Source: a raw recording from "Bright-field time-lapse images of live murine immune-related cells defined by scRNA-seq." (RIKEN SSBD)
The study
Single live mouse cells were filmed in bright field (Nikon Ti2-E, 20x objective), then isolated by an automated cell picker and profiled by single-cell RNA sequencing, which gave each cell its type. One set covers three cell lines (T cell, leukemia, hematopoietic progenitor); the other covers primary blood mononuclear cells (CD4+ T, CD8+ T and B cells).

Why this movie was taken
It is one recording of many, made to pair label-free movies of single cells with their sequencing-defined type; it was not chosen for any event. It shows one primary blood CD4+ T cell. There is no reporter: grey level is optical contrast and depends on focus. Single panel, one focal plane, 30 frames 1 min apart, 0 to 29 min. The 32 x 32 µm crop (0.08 µm per pixel as shown, enlarged 4x from 0.32 µm pixels) appears to be re-centred on the cell in each frame (inferred), so travel across the dish cannot be read. Contrast is fixed; no frames were dropped or averaged. No treatment, stimulus or control is recorded; medium, temperature and substrate are unknown.

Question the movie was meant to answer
No specific question is recorded; what can be seen of this cell's outline, size and internal contrast over 29 min, and does any of it change?

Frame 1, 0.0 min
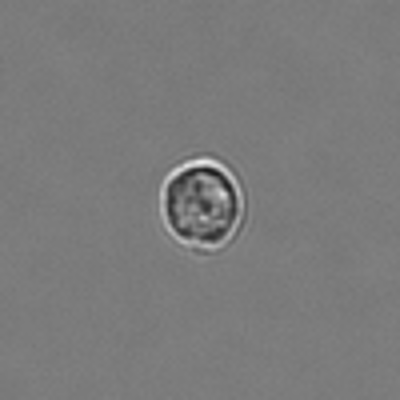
This primary mouse CD4+ T cell, identified as such by its sequenced transcriptome, appears to be resting. It is about 6 to 7 µm across, slightly elongated, and has neither a leading lamellipodium nor a trailing uropod. In blood, such cells are known to stay small and round: a cortex of actin, myosin and ERM proteins holds the membrane under tension, and a large, condensed nucleus leaves only a thin shell of cytoplasm. Chemokine or antigen-receptor signals can break that symmetry within minutes, polarising the cell or making it spread, whereas growth into a blast takes many hours.

The continuous refractile border suggests an intact plasma membrane, although bright field alone cannot prove viability. A shallow flattening or notch on one side could be a slight cortical irregularity or a small protrusion lying out of focus. The mottled interior probably combines clumped chromatin with overlying organelles; the central dark spot could be a chromatin clump or nucleolus, but its tone depends on focus.

With no recorded stimulus, the movie tests whether this cell holds its shape, size and texture for 29 minutes or ruffles, blebs, polarises or swells. Because the crop probably follows the cell, any travel has to be read against the fine fixed pattern of the background, not from the cell's place in the field.

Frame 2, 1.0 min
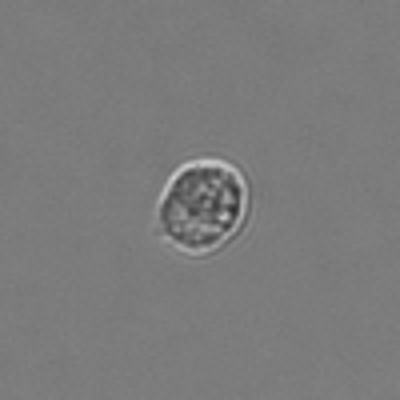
The T cell has changed shape or orientation within a minute, so its surface is less static than the "resting" label in my first note implied. Its long axis now lies obliquely, one flank is flatter, and the refractile border breaks on one side, where a faint, short projection extends beyond the cell body. This could be a small actin-driven ruffle or a microvillus-rich fold, or a membrane tag drifting out of focus. It is not yet a lamellipodium or uropod.

The cell has also shifted about 3 µm against the fixed background, so it is loosely attached at most, and may have rolled while its cortex was remodelled. A simple turn in the plane of view is not enough, because the interior does not match the earlier one at any rotation. The dark inner rim has also faded and the mottling looks finer, as a focus change would produce, so neither chromatin reorganisation nor the slightly larger outline (about 7 to 8 µm) should be read as real growth.

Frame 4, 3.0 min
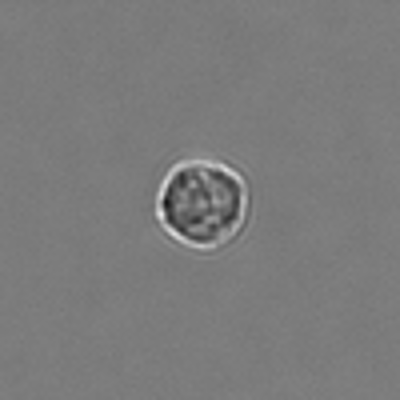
The T cell rounds up but keeps remodelling its edge, as expected of a living actomyosin cortex that makes small local adjustments without committing to polarity. The faint projection has gone by 2 min, so it was short-lived: either a ruffle or fold drawn back into the cortex, or one carried out of focus as the cell turned. By 3 min the long axis is lost and the cell is about 7 µm across in both directions. That is no sign of swelling or spreading, but the outline is gently angular rather than smooth.

On one flank a pale patch now interrupts the dark inner rim beneath the border. It could be a small cytoplasm-filled bulge beginning there, but one frame cannot separate that from tilt or focus.

The internal pattern differs every minute, even from 2 to 3 min, when the cell moves less than 1 µm, so the changes do not depend on the cell being carried along. Out-of-plane tumbling, organelle movement and focus drift all remain possible.

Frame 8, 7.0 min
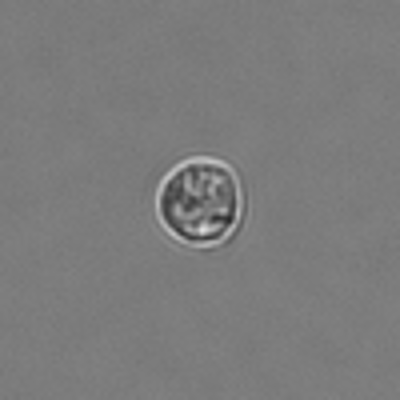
The T cell keeps deforming without choosing a front. At 4 min it is oval, drawn out toward the flank that showed the pale patch, where its border is also weakest. That fits a shallow bulge there, but by 5 min the long axis has swung to the other diagonal and the border is faint or interrupted elsewhere. By 7 min the cell is nearly round, about 7 µm across, with a continuous border and one slightly flattened flank. A polarising T cell would be expected to hold one axis and build a uropod. Here local cortical weakening and re-contraction, or tumbling of a slightly lopsided cell, is more likely.

The interior is rearranged in every frame, ending with a dark patch beside a bright one near the edge. Because the nucleus nearly fills such a cell, rotation or focus change explains this better than chromatin remodelling, though cytoplasmic organelles may also move. One-minute sampling could miss whole blebs or ruffles. The similar diameter argues against swelling or spreading.

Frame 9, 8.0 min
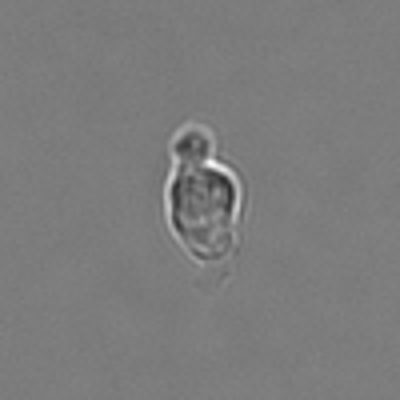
The T cell has broken its symmetry: within one minute the round cell, about 7 µm across, has become an elongated one about 11 µm long and 6 µm wide. A knob about 3 to 4 µm across joins the body at a narrowed neck, while the opposite end tapers, its border fades, and faint material extends beyond it. This resembles the "hand-mirror" shape of polarised lymphocytes, in which actin pushes out a thin front while myosin II squeezes the rear into a uropod.

The knob is at the trailing end. Against the fixed background the cell moves about 6 µm in this minute, and its tapered end advances about 7 µm while the knob end follows by only about 3 µm. The elongation therefore arises because the rear lags, as a uropod would. It need not mean crawling: round T cells in other recordings of this set are carried the same way, so a drifting cell held back at one spot could stretch similarly.

The knob is dark and textured, so it probably holds cytoplasm and organelles rather than being a clear, newly formed bleb, though a large bleb remains possible. The longer, narrower form suggests redistributed volume, not growth. A cell previously seen end-on could also have tipped over. Whether this axis persists will distinguish polarisation from a passing contraction.

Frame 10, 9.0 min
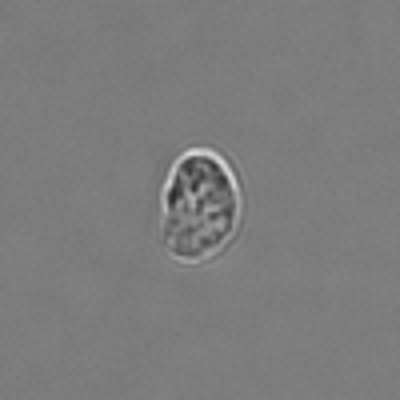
The T cell has taken back its knob within a minute but has not rounded up. The neck is gone, and the body is now a smooth oval about 9 µm long and 6 µm wide, still elongated along roughly the same axis. The cell has moved on by nearly 5 µm in the same direction: its trailing end advanced about 5 µm and its leading end less than 3 µm, so the rear caught up with the body. The knob's contents probably flowed forward as the cortex there contracted and the constriction relaxed. The shorter, fuller outline fits redistributed volume rather than loss of a fragment, although a knob tilted out of focus or hidden beneath the body is possible.

This is how a uropod or held-back tail would retract, but the tail was short-lived. A large bleb is also possible: in mouse killer T cells depleted of Arp2/3, blebs about 3 µm across retract in about half a minute, although those form at the front (PMC7028084). The faint material at the leading end has vanished, so no front is evident. The border is weaker along one flank near that end, possibly a locally thin edge or tilt. The surviving axis leaves weak polarity possible.

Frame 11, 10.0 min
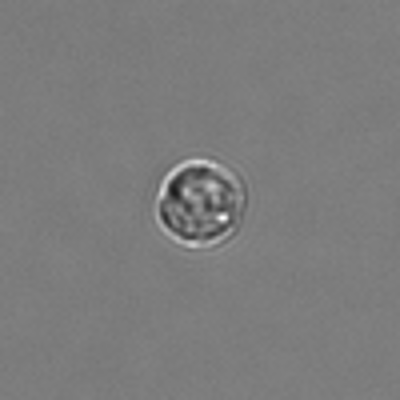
The T cell loses its remaining axis and rounds up within a minute, from an oval about 9 by 6 µm to a near circle about 7 µm across. Cortical tension probably pulled it back toward a sphere once whatever held it elongated, perhaps uneven contraction, relaxed. A 9 by 6 µm ellipsoid and a 7 µm sphere hold about the same volume, so no shrinkage is needed. An elongated cell tipped on end should look nearer 6 µm wide, which favours true rounding, though only weakly. The weak polarity I left open at 9 min has not lasted: the excursion that began at 8 min looks transient.

The surface is not uniform. A small step in the border lies beside a dark patch, perhaps the one present on that flank at 9 min, and the opposite flank has a broader, fainter edge, possibly a shallow bulge or tilt. The bright spot near that flank could be a refractile vesicle, lipid droplet or membrane fold brought into focus; its sudden appearance does not show that it formed now.

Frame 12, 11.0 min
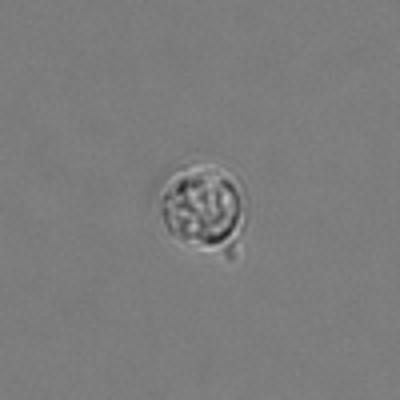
The T cell stays round, about 7 µm across, so cortical tension still holds the body near a sphere, but its surface is not bare. A small, low-contrast appendage, 1 to 1.5 µm across, now sits just outside the border on the flank where the bright spot lay a minute ago. It could be a short actin-based protrusion, a small bleb or a leftover membrane tag. It could also be a platelet or debris stuck to the cell, since platelets are about this size and often contaminate blood cell preparations.

The bright spot has disappeared as the appendage appears. My list of explanations for the spot should therefore include a surface projection seen end-on, which a slight roll would swing to the side, though one frame cannot show they are the same structure. The changed rim and mottling would fit such a roll or a focus shift. Similar faint material at 1 and 8 min makes a persistent tag plausible. With a round body, this alone is no evidence of renewed polarity.

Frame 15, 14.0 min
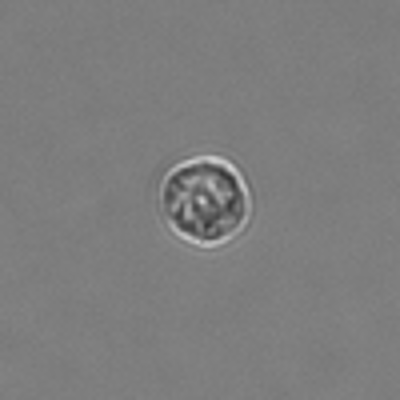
The T cell keeps its near-spherical form for another three minutes, so cortical tension holds the body at about 7 to 7.5 µm, yet it covers about 22 µm of the field in that time. A crawling T cell would be expected to hold a front and a tail; a round cell moving nearly 9 µm in a minute is more likely being carried, unattached or barely attached, and probably rolling. Round T cells in other recordings of this set drift the same way.

The appendage is gone by 12 min. The cell may have drawn in a short protrusion or bleb, or carried a tag out of view by turning, and an attached platelet or debris could simply have detached. At 12 min a blunt corner stands on a nearby flank, but it has flattened by 13 min, when the border is instead interrupted on the opposite side. By 14 min the border is continuous and only gently angular. Irregularities that do not stay in one place fit tumbling or local cortical adjustment better than a maintained front.

The interior still rearranges each minute, so the bright spot now near the centre cannot be matched to earlier ones. The thicker, brighter border probably reflects focus, so the slightly larger outline is not evidence of swelling. Since 10 min the cell has shown no second elongation, which supports a transient excursion.

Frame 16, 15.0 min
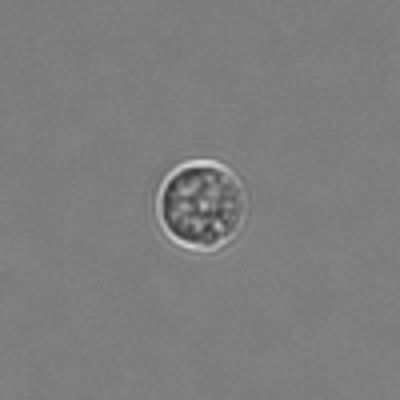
The T cell remains near-spherical at about 7.3 µm, so cortical tension still holds its overall shape, but its edge has become lopsided. Most of the outline is smoother than at 14 min, whereas on one flank the border thins and the dark inner rim disappears, with a small blunt corner where the strong and weak stretches meet. This may be a shallow, cytoplasm-rich bulge where the cortex has locally relaxed, with the corner marking its margin. A slight tilt of a cell with an off-centre nucleus would look similar. The outline does not extend on that side, so this is not a leading edge. Similar weak flanks at 3, 9 and 10 min did not become a lasting front.

A bright spot lies near the centre in both frames, but it need not be an organelle: a round, refractile cell can focus light there like a lens. The rest of the mottling has changed again, and the unchanged diameter gives no sign of swelling.

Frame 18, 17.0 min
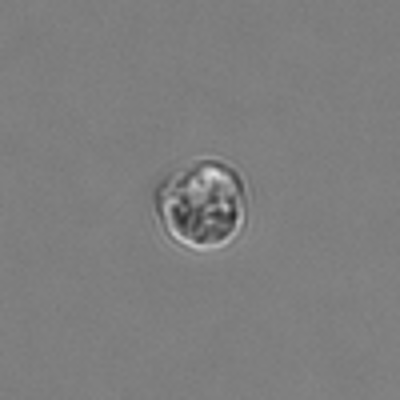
The T cell breaks its symmetry again, this time by reshaping one half rather than elongating as it did at 8 min. At 16 min it is still round, about 6.5 to 7 µm across, with a thinner border probably set by focus. By 17 min a low, fold-like projection stands about 1 µm off one flank, separated by a notch from a blunt bulge beside it. Actin-driven ruffling could produce the fold, and a local release of cortex the bulge, but a bleb seen obliquely is also possible.

The reshaped half now has a dark edge with a pale interior, while the other half keeps its bright border and dark mottling. The two halves therefore probably differ in height or thickness. The pale part may be cytoplasm-rich, with the nucleus toward the other side, though tilt could mimic this. The weak flank at 15 min lay elsewhere, so it did not mark where this protrusion would form. One frame cannot establish a front.

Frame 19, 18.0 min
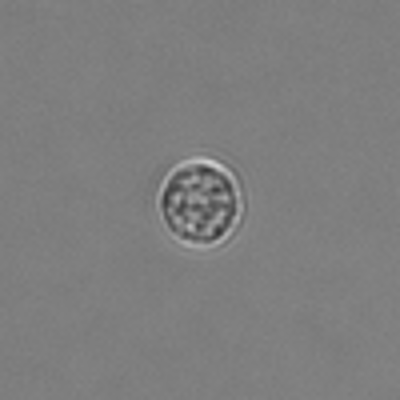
The T cell undoes its half-and-half reshaping within a minute and returns to a smooth, nearly round form, about 7.0 by 7.4 µm. The fold and notch have gone, and a continuous border now encloses an almost complete dark inner rim. Actomyosin contraction beneath the membrane probably drew the fold and bulge back in, as a ruffle or bleb retracts. The cell could instead have rolled so that the bulge lies above or below the focal plane, hidden against the body.

The difference between the pale and dark halves has also vanished, and fine mottling now spreads evenly across the cell. That weakens my suggestion of a nucleus pushed to one side: a local, temporary difference in thickness or tilt is enough. The speckles may include chromatin clumps, but focus also shapes them. Like the elongation at 8 min, this excursion left no lasting front and little change in overall size, so it supports neither stable polarity nor swelling.

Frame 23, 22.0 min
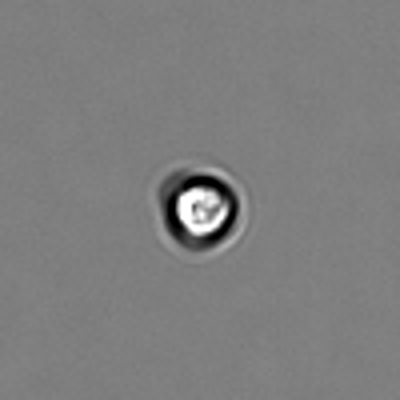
The T cell pushes out another short protrusion at 21 min, then probably shifts relative to the focal plane. Through 19 and 20 min it stays near-round and only gently angular. By 21 min one flank tapers to a blunt, granular tip reaching roughly 1.5 µm past the body, giving a teardrop shape, while the border elsewhere fades. Actin-driven extension or a local bulge of cytoplasm could produce this; a tag turned into view remains possible.

At 22 min the cell shows a bright centre inside a thick dark ring. This is the lens effect of a rounded, refractile cell seen out of focus, so either the cell rose or sank, or the focus jumped. It is not evidence of shrinkage, nuclear condensation or death, and it makes size unreliable. A less refractile, probably thinner lobe still flanks the ring near the earlier tip, so asymmetry persists, although I cannot tell whether it is the same protrusion.

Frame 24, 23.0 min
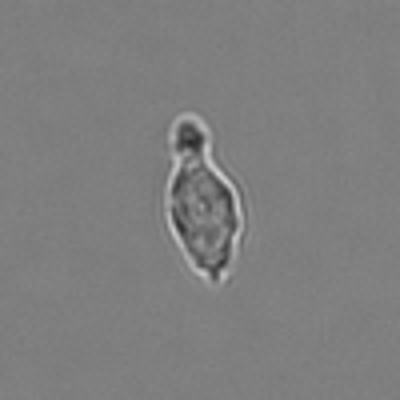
The T cell elongates again, more strongly than at 8 min, into a hand-mirror shape about 13 µm long and 6 µm wide. A dark knob about 3 µm across sits beyond a narrowed neck, and the opposite end tapers to a tiny dark spike. As at 8 min, the knob trails: the cell moves about 10 µm in this minute, its longest move so far, and the spiked end advances about 13 µm while the knob end advances about 7 µm. The knob could be a uropod squeezed off by actomyosin, or a tail dragged behind a drifting cell; because it too moved about a cell's width, it has not been anchored in one place since 22 min. The spike could be a short protrusion at the front or a membrane tag.

The speed alone does not settle this. Human naive T cells given chemokine crawl at about 14 µm/min while attached and move at about 6 µm/min while detached (PMC10562802), but this cell has also moved almost as fast while round. Body plus knob hold roughly the volume of the 7 µm sphere, so this is redistribution, not growth.

The sharp border and fine mottling return, supporting an optical origin for the dark ring at 22 min. The cell may have lifted or stood on end and since come down, so the elongation need not have formed within this minute. The repeat shows that the elongation at 8 min was not isolated: this cell seems able to polarise, or to be stretched, intermittently.

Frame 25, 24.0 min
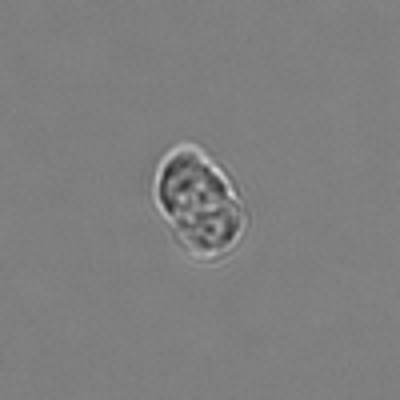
The T cell retracts its knob within a minute while staying elongated, as it did from 8 to 9 min: the 13 µm hand-mirror shape shortens to a blunt body about 9 to 9.5 µm long and 6 µm wide. This time the cell has almost stopped, moving less than 1 µm, and both ends draw in by about 2 µm. At 9 min, by contrast, the rear caught up with a body still moving forward. Shortening from both ends of a halted cell fits contraction of the cortex, with cytoplasm flowing back from the knob as the neck relaxes. A cell that has caught briefly on the dish and tilted would look similar. This outline could still hold the earlier volume, so nothing need have been shed. Such rapid loss weakens the case for a mature uropod.

The spike has also gone. The end where it lay, which led in the last minute, is now a broad, rounded lobe with a fainter border, set off by a shallow step on each flank, if the cell has not turned over. It may be a thinner, cytoplasm-rich bulge or a broadening front; tilt could give the same contrast. The coarser mottling across both halves may reflect folded membrane, organelles or focus, so the nucleus cannot be placed. Whether the lobe extends or rounds up will test for a front.

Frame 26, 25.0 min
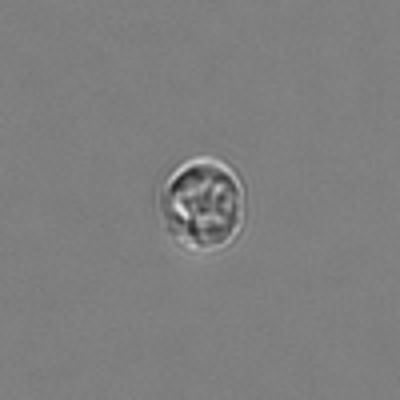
The T cell rounds up again, completing the same three-step sequence as at 8 to 10 min: knobbed, then oval, then nearly round. Its outline shortens within a minute from about 9.5 by 6 µm to about 6.5 by 7.5 µm, which could enclose a similar volume. Cortical tension probably drew the cell together as the uneven contraction relaxed, though a partly upright, tilted cell could look much the same. The rounded lobe did not extend, so the test I set at 24 min gives no support for a broadening front.

Rounding is incomplete. On one flank a bright streak continues into a dark one inside the outline, separating the main body from a pale, weakly bordered crescent. The streaks probably mark a membrane fold or cleft where a bulge, perhaps the remains of the lobe, lies against the body; a bleb seen obliquely would also fit. The repeated cycle suggests recurrent contractility without a lasting axis.

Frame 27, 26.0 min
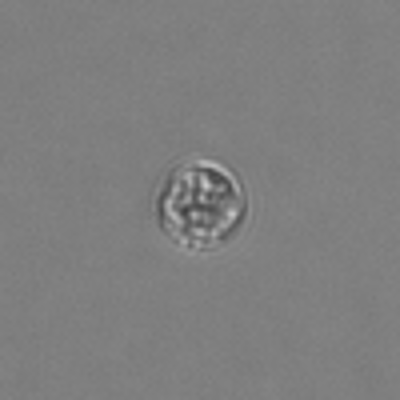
The T cell completes its rounding to about 7.2 by 7.5 µm, but it does not return to the smooth sphere seen at 18 min. The bright border with its dark inner rim survives along only one arc. Around most of the circumference the edge is now dark, with a bright band or granular zone just inside it, much as in the reshaped half at 17 min.

The cell margin there is probably lower or more sloped than the remaining dome, as if the pale crescent of 25 min had broadened around the body. Cytoplasm could be settling into a shallow skirt as cortical tension evens out, and the beaded edge may be small folds or ruffles. A tilted cell with a bulge beneath it could look similar.

The streaks that suggested a cleft have gone, so that fold was transient or has turned from view. The cell is a little wider but also shorter, and the area it covers has not grown, so it has rounded up rather than begun to spread.

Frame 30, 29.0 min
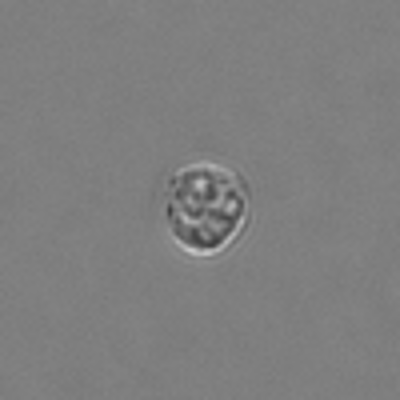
The T cell keeps remodelling its margin without spreading. At 27 min a pale gap separates a thin, dark arc from the main body along one flank, probably a membrane fold or the rim of a shallow bulge. By 28 min the arc is gone, leaving only tiny dark spots near the edge that could be small projections, tags or debris. By 29 min the bright border covers most of a slightly oval outline, about 6.5 by 7.6 µm, with one flank weak and beaded. The shallow skirt I proposed at 26 min did not enlarge, so it was a transient bulge or a tilt effect.

Over 29 minutes this cell neither grew nor swelled measurably. It twice elongated into a knobbed form and rounded up within about two minutes, and small irregularities came and went between. It also travelled about 125 µm across the field on a nearly straight path, in fits and starts of less than 1 to about 10 µm per minute. Other T cells in the set moved the same way while round, so much of this is probably drift. Recurrent cortical contractility without lasting polarity, in a loosely attached cell that is carried along and tumbles, fits best. Its interior changed every minute, but focus and rotation prevent reading that as nuclear or organelle reorganisation.

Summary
A blood CD4+ T cell keeps a small, round body because its actomyosin cortex holds the membrane under tension. Local weakening or uneven contraction of that cortex can push cytoplasm outward, and renewed contraction can draw it back. This cell was near-round, about 7 µm across, for most of the movie, with small changes at its edge. At 8 min it became a hand-mirror shape about 11 µm long with a knob at its trailing end; it was oval at 9 min and round at 10 min. A fold and bulge appeared at 17 min and were gone by 18 min. After a short protrusion at 21 min and a focus-affected frame at 22 min, it elongated again at 23 min, to about 13 µm, lost the knob by 24 min and was nearly round at 25–26 min. Meanwhile it moved about 125 µm, nearly straight but in fits and starts. Round T cells in other recordings of the set move the same way, so much of this is probably drift of a loosely attached cell, with some tumbling. Recurrent contractility with brief polarity, or brief stretching of a partly held cell, probably explains the elongations. No actin, myosin or adhesion was imaged, so the mechanism is inferred.

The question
The movie answers this partly. It is clear that the outline changes: the round frames at 0 and 15 min contrast with the knobbed ones at 8 and 23 min, and the cell is near-round again at 29 min. True size shows no measurable trend: the border's diameter stays close to 6.5–6.9 µm in most round frames. Projected length nearly doubles, but rough volume estimates for the knobbed, oval and round shapes agree within about a quarter, so redistribution is more likely than growth; depth was not measured. Internal contrast changes in every frame, but one focal plane cannot separate organelle or chromatin movement from rotation and focus, as the dark ring at 22 min shows. Sampling once a minute also leaves open whether each elongation formed within a minute or was revealed by tipping.

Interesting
1. The knob trails at both 8 and 23 min: the opposite end advances about twice as far in that minute. I am fairly confident of this, less of its meaning. It could be a uropod, or a tail held back by weak adhesion while the cell drifts. Human naive T cells attach only intermittently to ICAM-1 (PMC10562802). Label the centrosome and ERM proteins, track neighbouring cells or beads to subtract drift, and use interference reflection imaging to show attachment.

2. The leading end has faint material beyond it at 8 min and a spike at 23 min. This could be a small leading protrusion, a tether or debris. Confidence is low. A membrane dye imaged every few seconds would show whether it extends before the cell moves.

3. The knob is lost within a minute both times, with oval then round forms following, but not in the same way: at 9 min the rear catches up with a moving cell, whereas at 24 min the cell has almost stopped and both ends draw in. Similar brief polarity without lasting displacement is known from human naive T cells given serum rich in S1P (PMC10562802); whether serum was present here is unrecorded. A large bleb is also possible. Image actin and myosin in 3D every few seconds, with and without ROCK or myosin II inhibition.

